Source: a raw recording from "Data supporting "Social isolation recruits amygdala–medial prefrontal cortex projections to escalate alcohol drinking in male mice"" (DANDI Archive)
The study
The authors image neurons of the basolateral amygdala or medial prefrontal cortex in male mice, before or during social isolation, in a cued drinking task and a resident-intruder task. They ask how isolation and the amygdala-prefrontal pathway affect alcohol drinking and neural responses to alcohol and social contact.

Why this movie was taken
It is one of many resident-intruder recordings, made to compare prefrontal activity before and after isolation, with and without stimulation of amygdala axon terminals. Mouse M1-1 (C57BL/6J) moves freely in its home cage before isolation, on a no-stimulation day. An unfamiliar juvenile was added roughly 40 s before the clip and stays throughout; contact times are not stored. Prelimbic cortex is imaged by one-photon miniscope through a 0.5 mm GRIN lens; GCaMP7f brightens when a neuron is active. Chrimson was targeted to amygdala neurons for stimulation. Left: background-filtered fluorescence. Right: each pixel minus its 25th percentile in the clip, a difference, not dF/F. The clip is a 59.7 s excerpt: 200 frames about 0.3 s apart, each averaging 3 raw frames. Motion and bleaching were not corrected for this clip; scale not recorded.

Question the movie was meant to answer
Does prelimbic activity change over time while a juvenile is present, and where in the field?

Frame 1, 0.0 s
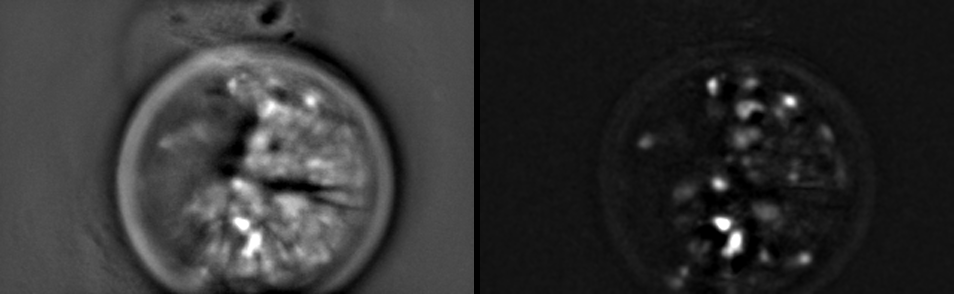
Neurons of the prelimbic cortex are being watched through a GRIN lens in an awake mouse that has shared its cage with an unfamiliar juvenile for about 40 s. Most are probably pyramidal cells, which in other work combine input from the amygdala, thalamus, hippocampus and local interneurons, and send output to regions that guide social approach and avoidance. When a cell fires, calcium enters through voltage-gated channels and GCaMP7f brightens; the signal outlasts the spikes by a fraction of a second or more, so each glow reports recent firing. Amygdala axons are not stimulated today, so any change should reflect the animal's own behaviour and internal state. The recording asks which cells change as the encounter goes on.

At the outset activity is sparse and uneven. Roughly a dozen cell-sized spots stand above their own low level, led by two neighbouring sources on the near side of the lens edge's halfway line, below the vessel junction, and by a cell near the upper lens edge that almost matches them. Most of the labelled tissue stays close to baseline. Broader, fainter patches are probably deeper cells or blurred neuropil. Dark branching tracks are probably blood vessels absorbing light, and the dim sector beyond them holds one clear active spot, perhaps because expression or focus is poorer there. One frame cannot link these cells to social contact.

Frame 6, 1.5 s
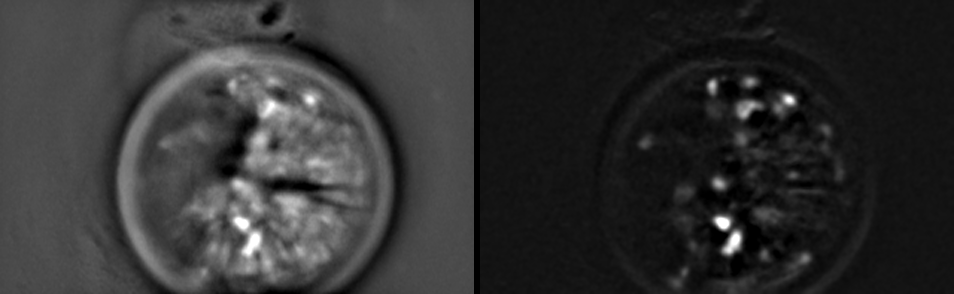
A few prelimbic cells are winding down while the most active ones hold steady, so the population is not changing as a block. Two broad, dim patches, one between the vessel tracks and the upper active group and one beside the leading pair, fade gradually over the 1.5 s. The compact cell above the pair falls fastest, losing almost a third of its signal, and the lone cell in the dim sector weakens less. This is probably the tail of earlier firing: spiking slows, pumps and exchangers clear calcium from the cytoplasm, and GCaMP7f dims as it lets calcium go.

The leading pair and several cells near the upper lens edge stay high. GCaMP7f signals usually fall substantially within a second or so after a brief burst, so these cells are probably still firing, although the pair's display is saturated and could hide a modest decline. No clear new cell lights up. Thin streaks growing along the vessel branches fit slight brain movement better than neural activity.

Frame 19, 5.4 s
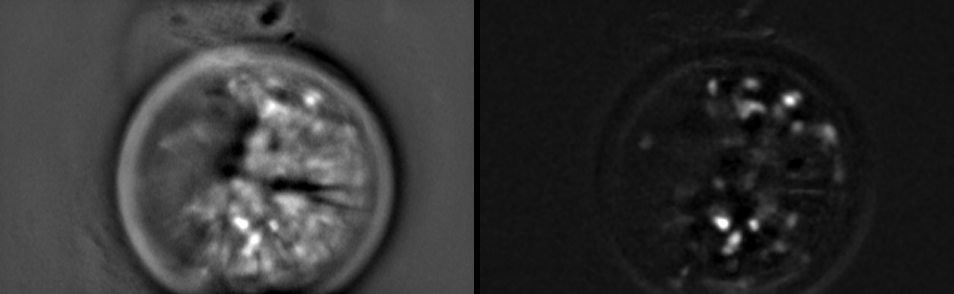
The active set of prelimbic cells is turning over: some wind down over seconds while others switch on within about a second. The lower source of the leading pair dims steadily as its partner stays bright, so the two are at least partly independent. The compact cell above them and the lone cell in the dim sector also keep fading. These declines outlast GCaMP7f's usual decay after a brief burst, so firing is probably tapering rather than stopping abruptly. In the upper group, one side of the arch-shaped source strengthens between about 2 and 3.6 s and then eases, a short bout beside steadier neighbours.

From about 4.5 s, a small cell beside the pair lights up and strengthens by 5.4 s, when another appears farther toward the lens edge. Across the vessel tracks, an already weakly active edge cell brightens and a compact neighbour joins it. Neighbouring cells hold position, so new spiking and calcium entry explain this better than brain movement. The near-coincident onsets could reflect shared input, perhaps tied to a change in behaviour, or chance; without contact times, the juvenile's role is unknown.

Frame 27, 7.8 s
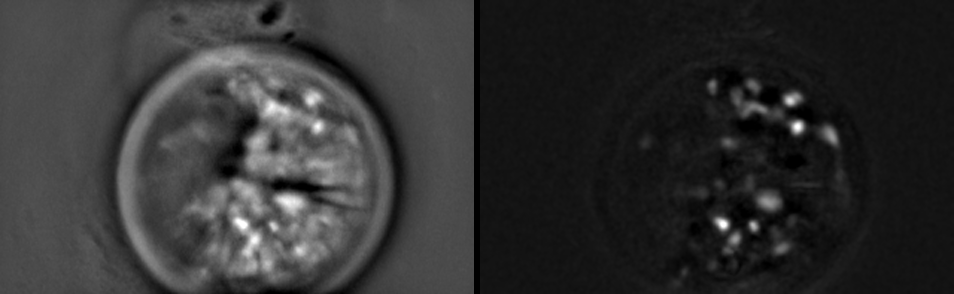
Prelimbic activity keeps shifting between cells, and the cells that switched on together near 5.4 s now part ways. Across the vessel tracks, the compact neighbour of the edge cell climbs steadily to become one of the brightest in the field, so calcium is entering faster than it is cleared, probably through sustained or rising firing. The small cell beside the leading pair stays bright until about 6.3 s and then declines, and its companion toward the lens edge nearly disappears. Their near-coincident onsets therefore did not lead to a shared time course; any common input must be brief or weighted differently in each cell.

Between the pair and the vessel, a broad patch ramps up over about 2 s. Its soft, wide outline suggests a deeper, out-of-focus cell or several overlapping ones. The pair's lower source keeps tapering, and its partner is now declining too, though more slowly and from a higher level. Nearby cells hold position, which argues against movement, but nothing here ties the changes to the juvenile.

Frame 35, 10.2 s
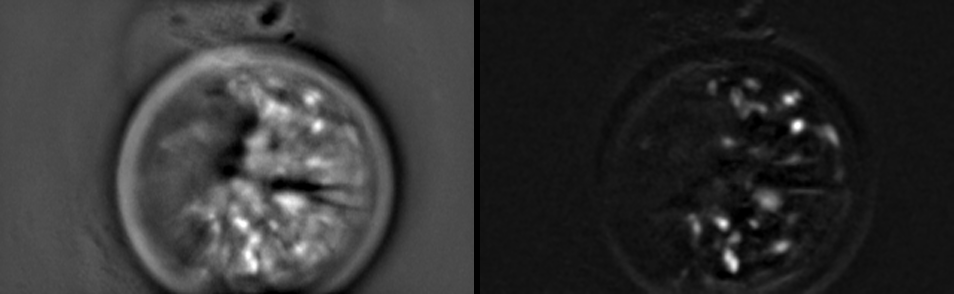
Firing is being recruited one cell at a time around the leading pair. Between the pair and the lens edge, a cell starts to brighten at about 8.1 s, is strong by 8.7 s and stays high. That is longer than the usual GCaMP7f decay after a brief burst, so its spiking has probably continued. On the pair's other flank, toward the dim sector, an elongated source emerges at about 9.3 s and strengthens through 10.2 s, while a cell nearer the lens edge brightens more gradually. These staggered onsets fit separately timed inputs or different thresholds better than one shared pulse.

The small cell beside the pair keeps fading and the broad patch levels off, so its calcium entry and clearance now roughly balance. Across the vessels, the compact cell dips slightly and recovers, remaining active. Stronger vessel streaks and lens outline at 10.2 s indicate slight movement, making the elongated source's exact shape uncertain, but its rise began earlier.

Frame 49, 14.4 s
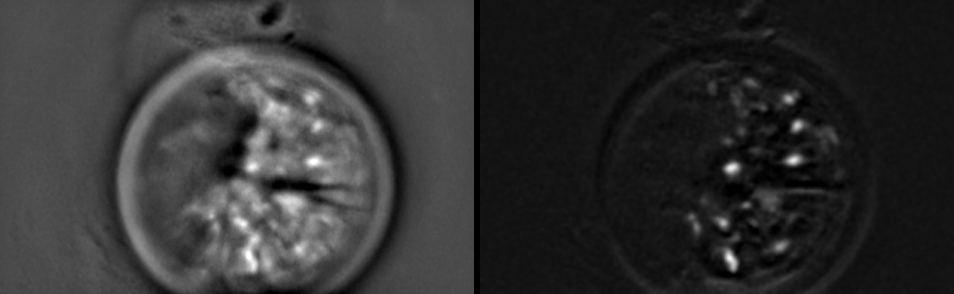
Prelimbic firing is shifting toward the vessel tracks: two cells there switch on about 2 s apart while several earlier contributors wind down. The first, beside the vessel junction, appears by 11.7 s, brightens steeply to about 12.9 s and stays high, so continued spiking probably keeps replenishing its calcium. The second, between the vessel branch and the compact cell active since about 5 s, emerges clearly by 13.8 s and is stronger at 14.4 s. Vessel streaks strengthen again from 12.9 s, so slight movement may add to the second rise, but the first began when they were weak.

Meanwhile the compact cell and its edge neighbour dim together over about 3 s, and the broad patch loses the plateau it held near 10 s. Such slow declines suggest tapering firing. Both members of the original leading pair have now faded, the upper one to less than half its first level and the lower one almost completely. The bright signal near them comes instead from the cell nearer the lens edge that switched on at about 8 s; it peaks near 12.3 s and then eases. Local inhibition could link the gains and losses, but independent inputs would look the same here, and no contact times tie either to the juvenile.

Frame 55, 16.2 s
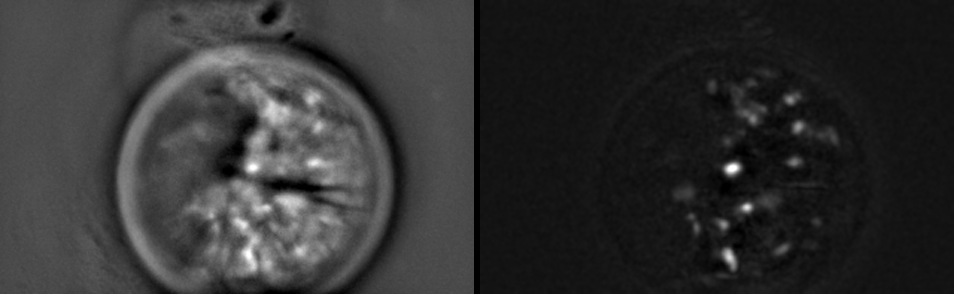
Two prelimbic cells recruited near the vessels now diverge. The cell at the vessel junction brightens further until about 15.3 s and then stays high, so it is probably still firing. The later one, nearer the compact cell, dims over the whole 1.8 s, as expected if a short bout of firing ended and calcium was cleared. Vessel streaks weaken over the same period, so movement may have inflated that cell's earlier peak, while the junction cell's rise against this trend supports real activity.

Across the vessel branch, a small cell already faintly lit at 14.4 s climbs steadily through 16.2 s, and a cluster near the upper lens edge strengthens from about 15.3 s. In the dim sector, a broad, faint patch emerges by 15.3 s, probably a deeper cell or blurred neuropil, so activity there is not limited to the lone early cell. The patch beside the vessel fades further. Such mixed timing favours cell-specific drive over a population-wide response; its link to the juvenile remains unknown.

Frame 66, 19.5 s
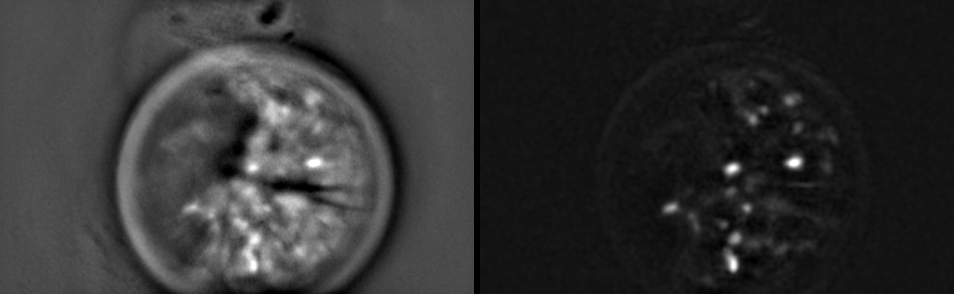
One prelimbic cell near the vessel branch abruptly starts strong firing, after a weak state until 17.4 s. It brightens sharply by 18.0 s, becomes one of the brightest cells by 18.9 s and holds at 19.5 s. Its position matches the cell that had been fading since 14.4 s, so its earlier dim phase was probably a pause between bouts. Vessel streaks do not jump with it, which favours rapid calcium entry over movement.

Recruitment also spreads elsewhere. At the dim sector's border, a compact source emerges by about 18.0 s and climbs through 19.5 s as the broad patch beside it fades; the two probably reflect different sources. From 18.9 s a source lights up at the place where the lower member of the original leading pair faded by about 13 s, so this is probably a new bout in the same cell. The upper member is still fading. Faint glow nearby may be neuropil or out-of-focus cells. The small cell across the branch declines from about 16.8 s, and the junction cell weakens modestly. Staggered onsets and losses again favour separate drives, with no known link to the juvenile.

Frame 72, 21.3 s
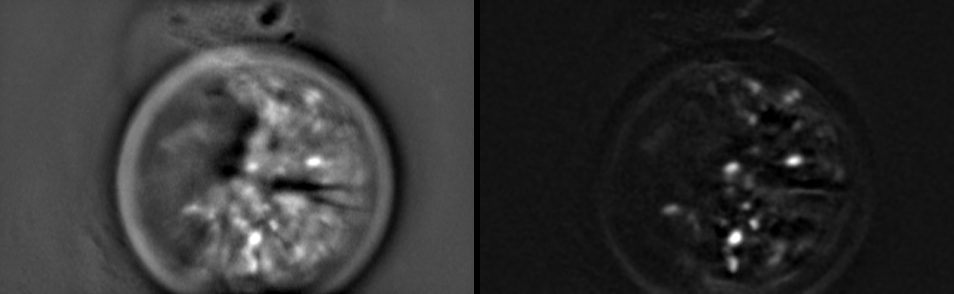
Strong firing returns to the site of the original leading pair as the cell beside it toward the lens edge winds down. The reactivated source, at the place of the pair's lower member, climbs steadily from 19.5 s, is the brightest in the field by about 21 s and stays high, so calcium is entering faster than it is cleared. Its upper partner is now close to its low level, so the two members no longer act together. The cell nearer the lens edge, bright since about 8 s, dims over the same interval, as does the compact source at the dim sector's border, probably as their firing tapers. Local inhibition could explain this exchange, but so could independent inputs.

Between the rising cell and the vessels, a small cell emerges at 20.7 s and strengthens by 21.0 s. It sits where the small cell beside the pair fired from about 4.5 to 9 s, so this is probably its second bout. A faint curved patch toward the lens edge probably reflects neuropil or deeper cells. The vessel-branch cell remains strongly active. At 21.3 s, dark gaps, vessel streaks and the lens outline sharpen together, indicating brain movement, so small changes in that last frame are unreliable.

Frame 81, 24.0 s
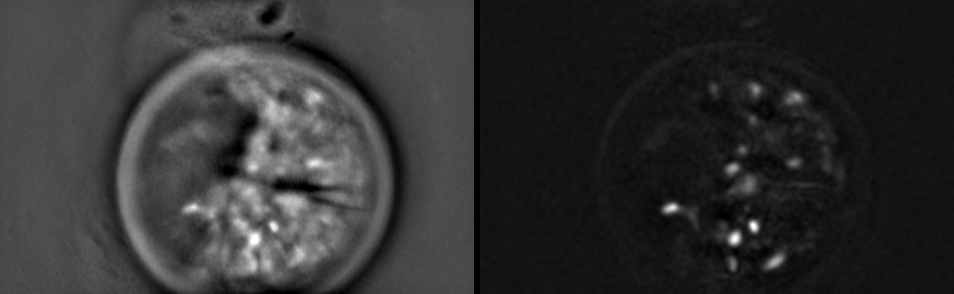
Prelimbic firing moves away from the vessel-branch cell and builds in several other places. That cell fades steadily over 2.7 s, slower than GCaMP7f's usual decay after a brief burst, so its firing is probably tapering. The small cell that emerged at 20.7 s, beside the reactivated lower member of the original pair, instead overtakes that neighbour by about 22.5 s to become the brightest in the field, then dips by 24.0 s. The two are therefore active together, which argues against a simple one-for-one handover by inhibition.

The source at the dim sector's border reverses its decline, climbing from about 22.8 s to become one of the brightest, as expected of a second bout. Toward the lens edge, the curved patch sharpens into an elongated bright source, so it now looks more like a cell than neuropil. Beside the junction cell, a broad glow spreads from about 22.8 s, probably deeper cells or neuropil. These gains do not follow the fluctuating vessel streaks, and no behavioural trigger is known.

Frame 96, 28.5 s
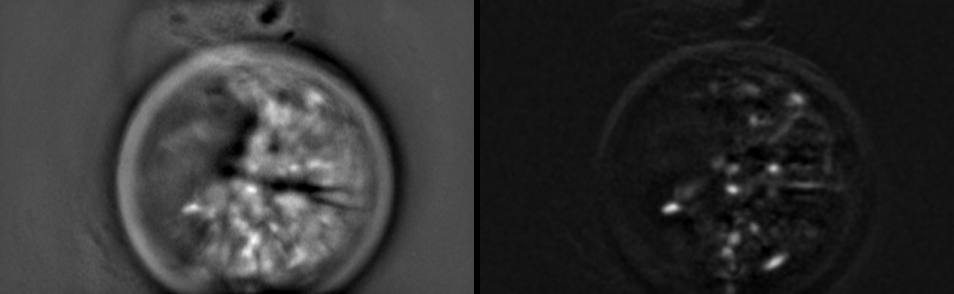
Prelimbic firing builds again at the vessel junction while two neighbours farther from it, the reactivated lower member of the original pair and the small cell beside it, wind down together. Just beside the junction cell, a compact neighbour appears by 25.5 s, becomes one of the brightest by 26.4 s and holds through 27.6 s, so its spiking probably continued past the initial rise. The broad glow fades meanwhile but remains separately visible, suggesting a different, perhaps deeper source. The two declining cells dim over about 4 s, slowly enough to suggest tapering firing. Their earlier overlap and shared decline fit common input, though coincidence is possible.

The dim-sector border cell peaks near 25.2 s as the brightest in the field and then eases, remaining strong, while the elongated lens-edge cell changes little. Across the vessel branch, a cell weakly active at 26.4 s brightens sharply by 27.6 s, after its neighbour, the earlier vessel-branch cell, has nearly faded. At 28.5 s, vessel streaks and the lens outline sharpen with brain movement, making new faint patches unreliable; the main onsets came earlier. The juvenile's role remains unknown.

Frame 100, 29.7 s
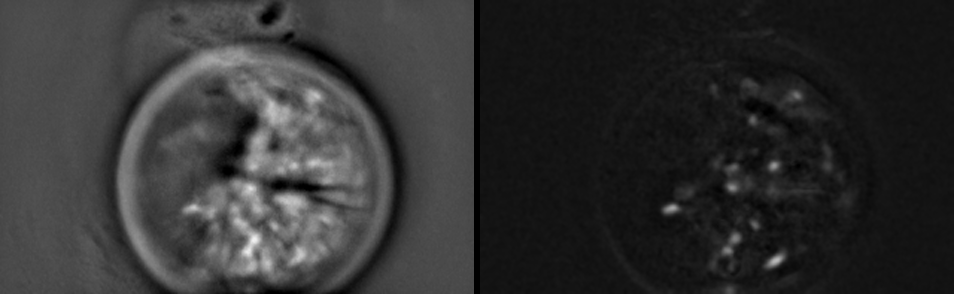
Prelimbic activity keeps easing over this 1.2 s, with the same cells staying active and no clear new one recruited. The brighter of the two cells at the vessel junction dims stepwise from 28.5 s, and the cell across the vessel branch that had switched on by 27.6 s weakens alongside it. The dim-sector border cell loses about a quarter of its signal over the same interval. All three remain above their own low level, so their firing has probably slowed rather than stopped, letting calcium clearance outpace entry. The elongated lens-edge cell stays strong, so the easing is not uniform.

A faint glow beside the brighter junction cell from about 29.1 s may be neuropil or a deeper cell. At 29.7 s the vessel streaks fade as a dark band opens near the upper active group, a pattern that fits brain movement. The last step of each decline is therefore less certain, but the dimming had begun earlier.

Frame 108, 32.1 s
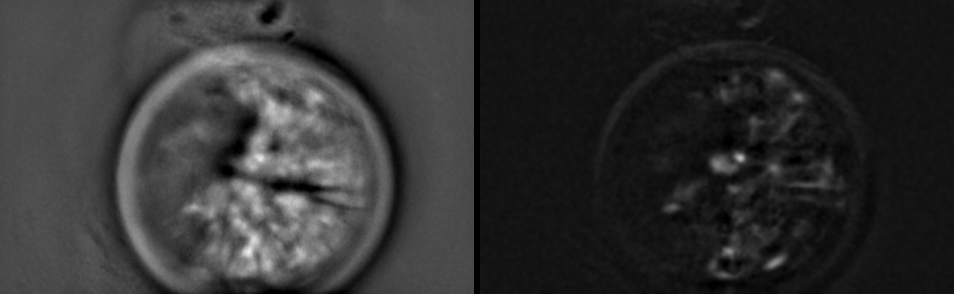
Two adjacent prelimbic sources at the vessel junction start firing together, ending the brief lull. A compact cell, faint at 30.0 s, is bright by 30.6 s, peaks at about 31.2 s and eases only slightly by 32.1 s. Beside it, a broad source rises over the same 0.6 s and stays high, so spiking probably continues in both. The broad source spreads across the weaker spot seen there at 29.7 s, so it may be a deeper cell or several overlapping ones; the faint glow noted at 29.1 s may have been its start. Shared input could explain the paired onset, though blurred light from one source can contaminate the other.

The previously brighter junction cell, the cell across the vessel branch and the dim-sector border cell keep fading, while the elongated lens-edge cell stays active. The paired rise precedes the sharpened vessel streaks and lens outline at 31.8 s, which indicate brain movement and make the diffuse patches appearing then unreliable.

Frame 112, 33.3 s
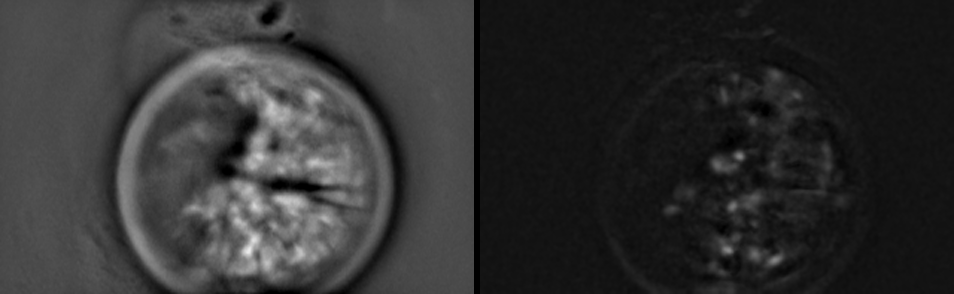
Prelimbic firing starts to build between the vessels and the leading pair as the two sources at the vessel junction ease together. There, a broad, faint patch emerges at 32.7 s and strengthens by 33.0 s, then a compact cell beside it appears and brightens clearly by 33.3 s. The patch is probably a deeper cell or neuropil, while the compact source fits the start of spiking in a single neuron. Another spot rises from 33.0 s next to the elongated lens-edge cell, which is itself dimming.

The vessel streaks weaken and the lens outline changes between 32.7 and 33.0 s, so the brain shifted just as these gains began. The compact cell's further rise after that step favours real calcium entry, but the onsets need later frames to confirm them. The junction pair declines only slowly, so both sources are probably still firing at a lower rate; their shared decline weakly supports common input, though blurred light or a focus shift could also produce it.

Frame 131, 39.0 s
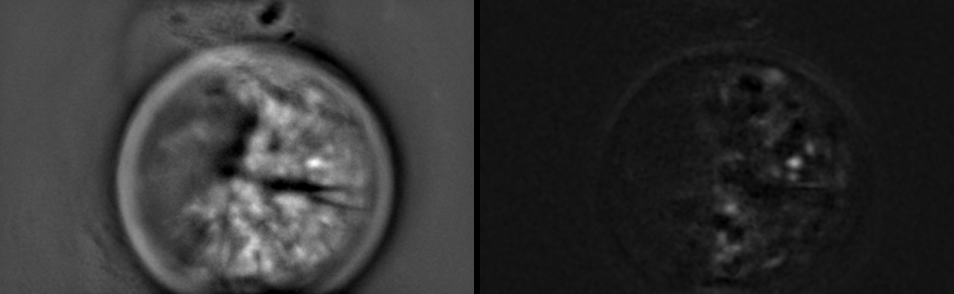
Prelimbic activity sinks to its quietest so far, and the little strong firing left shifts from the vessel junction to a small cluster on the upper side of the vessel branch. Between 36 and 39 s the summed rise above baseline is only about a tenth of that in the first 3 s, with usually one or two clear sources where about a dozen stood at the start. Fewer cells are therefore firing strongly, not just different ones.

In the cluster, three cells take turns. Two appear together by 34.2 s, amid bands that fit brain movement. The one nearer the vessel brightens strongly by 35.1 s and declines over about 4 s, probably as firing tapers, while its partner nearly vanishes by 36.0 s. That partner sits where the vessel-branch cell fired from 14 to 24 s, so it is probably the same neuron. An elongated neighbour toward the lens edge is active from about 36.0 to 38.1 s. By 39.0 s the partner is the brightest cell in the field, a rise within 0.9 s that fits a strong new burst without matching vessel streaks.

The junction pair and the dim-sector border cell fade nearly to their low levels. The compact cell between the vessels and the leading pair dims until 36.0 s, then recovers, supporting real firing despite its uncertain onset. The sequence could reflect local competition or separate inputs; its link to the juvenile remains unknown.

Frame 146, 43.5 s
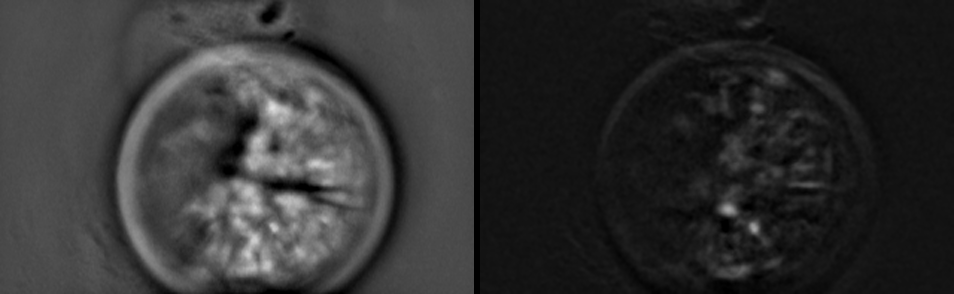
Strong firing moves from the cluster above the vessel branch to one cell below the vessel junction, probably the compact cell recovering since 36.0 s. Moderately active at 39.0 s, it brightens sharply by 39.6 s, is strongest at about 41.4 to 42.0 s and eases by 43.5 s. A glow this long outlasts GCaMP7f's usual decay after a brief burst, so spiking probably continued for at least 2 s before slowing. The vessel-branch cell that led the cluster fades into the background by 41.4 s, so this latest bout was short. The rest of the field stays quiet.

The dark zone beside the active cell, deepest around 40.5 to 42.6 s, includes the place of the original pair's lower member. It is deeper than the faint dark halo that background filtering leaves around most bright cells, so that member may be quieter than its usual low level. This is still weak evidence for inhibition. At 43.5 s a compact source is bright next to it, at the position of the small cell that fired near 6 and 23 s, probably in a third bout. Vessel streaks and the lens outline sharpen then with brain movement, so this onset and the diffuse glow above the junction remain provisional. No trigger from the juvenile is known.

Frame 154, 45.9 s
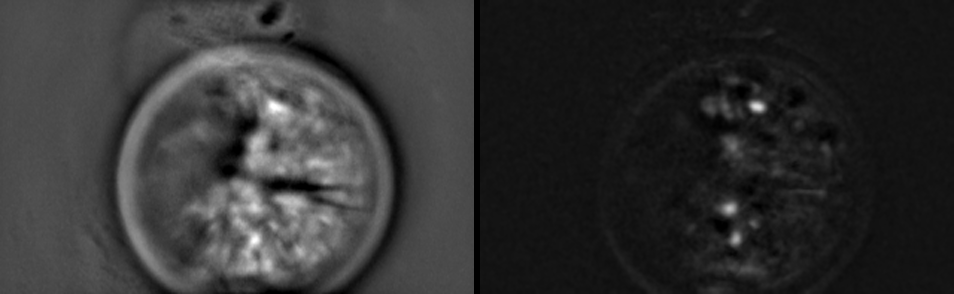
Prelimbic firing builds at two separate sites, the upper active group and the cells below the vessel junction, lifting the field out of its quiet spell. In the upper group, a cell that was only weakly lit at 43.5 s climbs steadily, becomes the brightest in the field by about 45.0 s and still holds at 45.9 s, so calcium entry has outpaced clearance for over a second. Two dimmer sources beside it strengthen by 44.4 s and then level off. Vessel streaks and the lens outline weaken during these rises, which favours real activity.

Below the junction, the small cell bright at 43.5 s fades as a neighbour emerges at 43.8 s and stays bright from 44.4 s. That neighbour lies at the place of the original pair's lower member, lately darker than its low level. The same two cells were active together from about 21 to 28 s, so their renewed overlap hints at shared input, though two episodes could be chance. The long-active cell dips slightly, then recovers, so its firing probably continues. The glow above the junction persists with less movement, supporting a deeper active source. Shared input to both sites is possible but untested, and the juvenile's role remains unknown.

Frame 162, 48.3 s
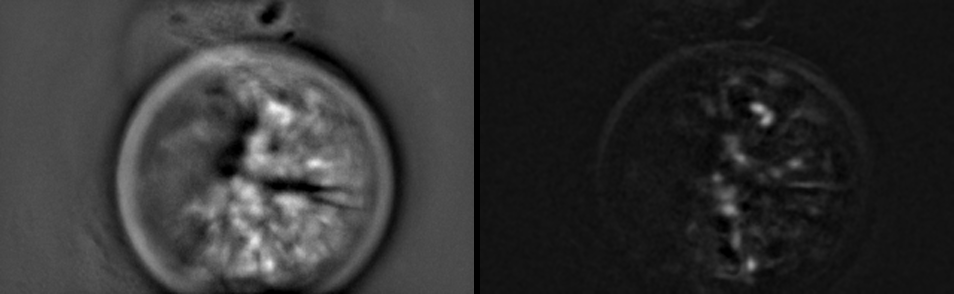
Prelimbic firing is spreading from established cells to new ones, several of them immediate neighbours. In the upper group, a cell touching the brightest one appears faintly at 46.2 s, is clear by 46.8 s and nearly matches it by 48.3 s, while that first cell eases modestly and the two dimmer sources beside them fade. Above the vessel branch, the cell that fired near 14, 20, 34 and 39 s probably starts again: it emerges by 46.8 s, peaks near 47.4 s and then weakens a little, in a weaker bout than before. A compact cell toward the lens edge also switches on by 46.8 s. These near-coincident starts could reflect shared input or chance.

Below the junction, the two established cells dim gradually, probably as firing tapers, while a broad source beside the long-active one builds from 46.8 s, perhaps a deeper cell. These onsets precede the brain movement that sharpens the vessel streaks and lens outline from 48.0 s. The compact spot appearing within the junction glow at 48.3 s therefore remains provisional, and no link to the juvenile is established.

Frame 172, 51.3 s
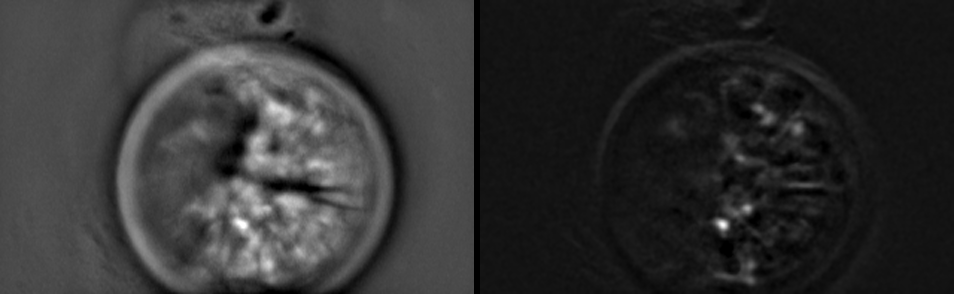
Prelimbic firing returns to the upper member of the original leading pair, after about 25 s near its low level. A compact source at that position, faint at 49.2 s, is clear by 49.8 s and climbs to become the brightest in the field at 51.3 s, so its calcium entry has outpaced clearance for about 2 s, as expected of sustained or rising firing. A smaller neighbour, probably the small cell across the vessel branch active from 15 to 20 s, brightens almost in step with it. The broader source beside them, high at 48.9 s, fades meanwhile. The pair's lower member sinks to its low level by about 50 s, so the two members again behave independently.

Above the vessel branch, the spot at the junction flares by 48.9 s, at the position of the compact cell that fired near 31 s, then tapers over 2 s, while a source below the branch completes a shorter bout from 48.9 to about 50.7 s. The two upper-group neighbours dim together, which fits shared drive but does not prove it. Stronger vessel streaks late on suggest movement, so the faint dim-sector patch and the spot rising at the site of the early compact cell across the vessels are provisional. No link to the juvenile is established.

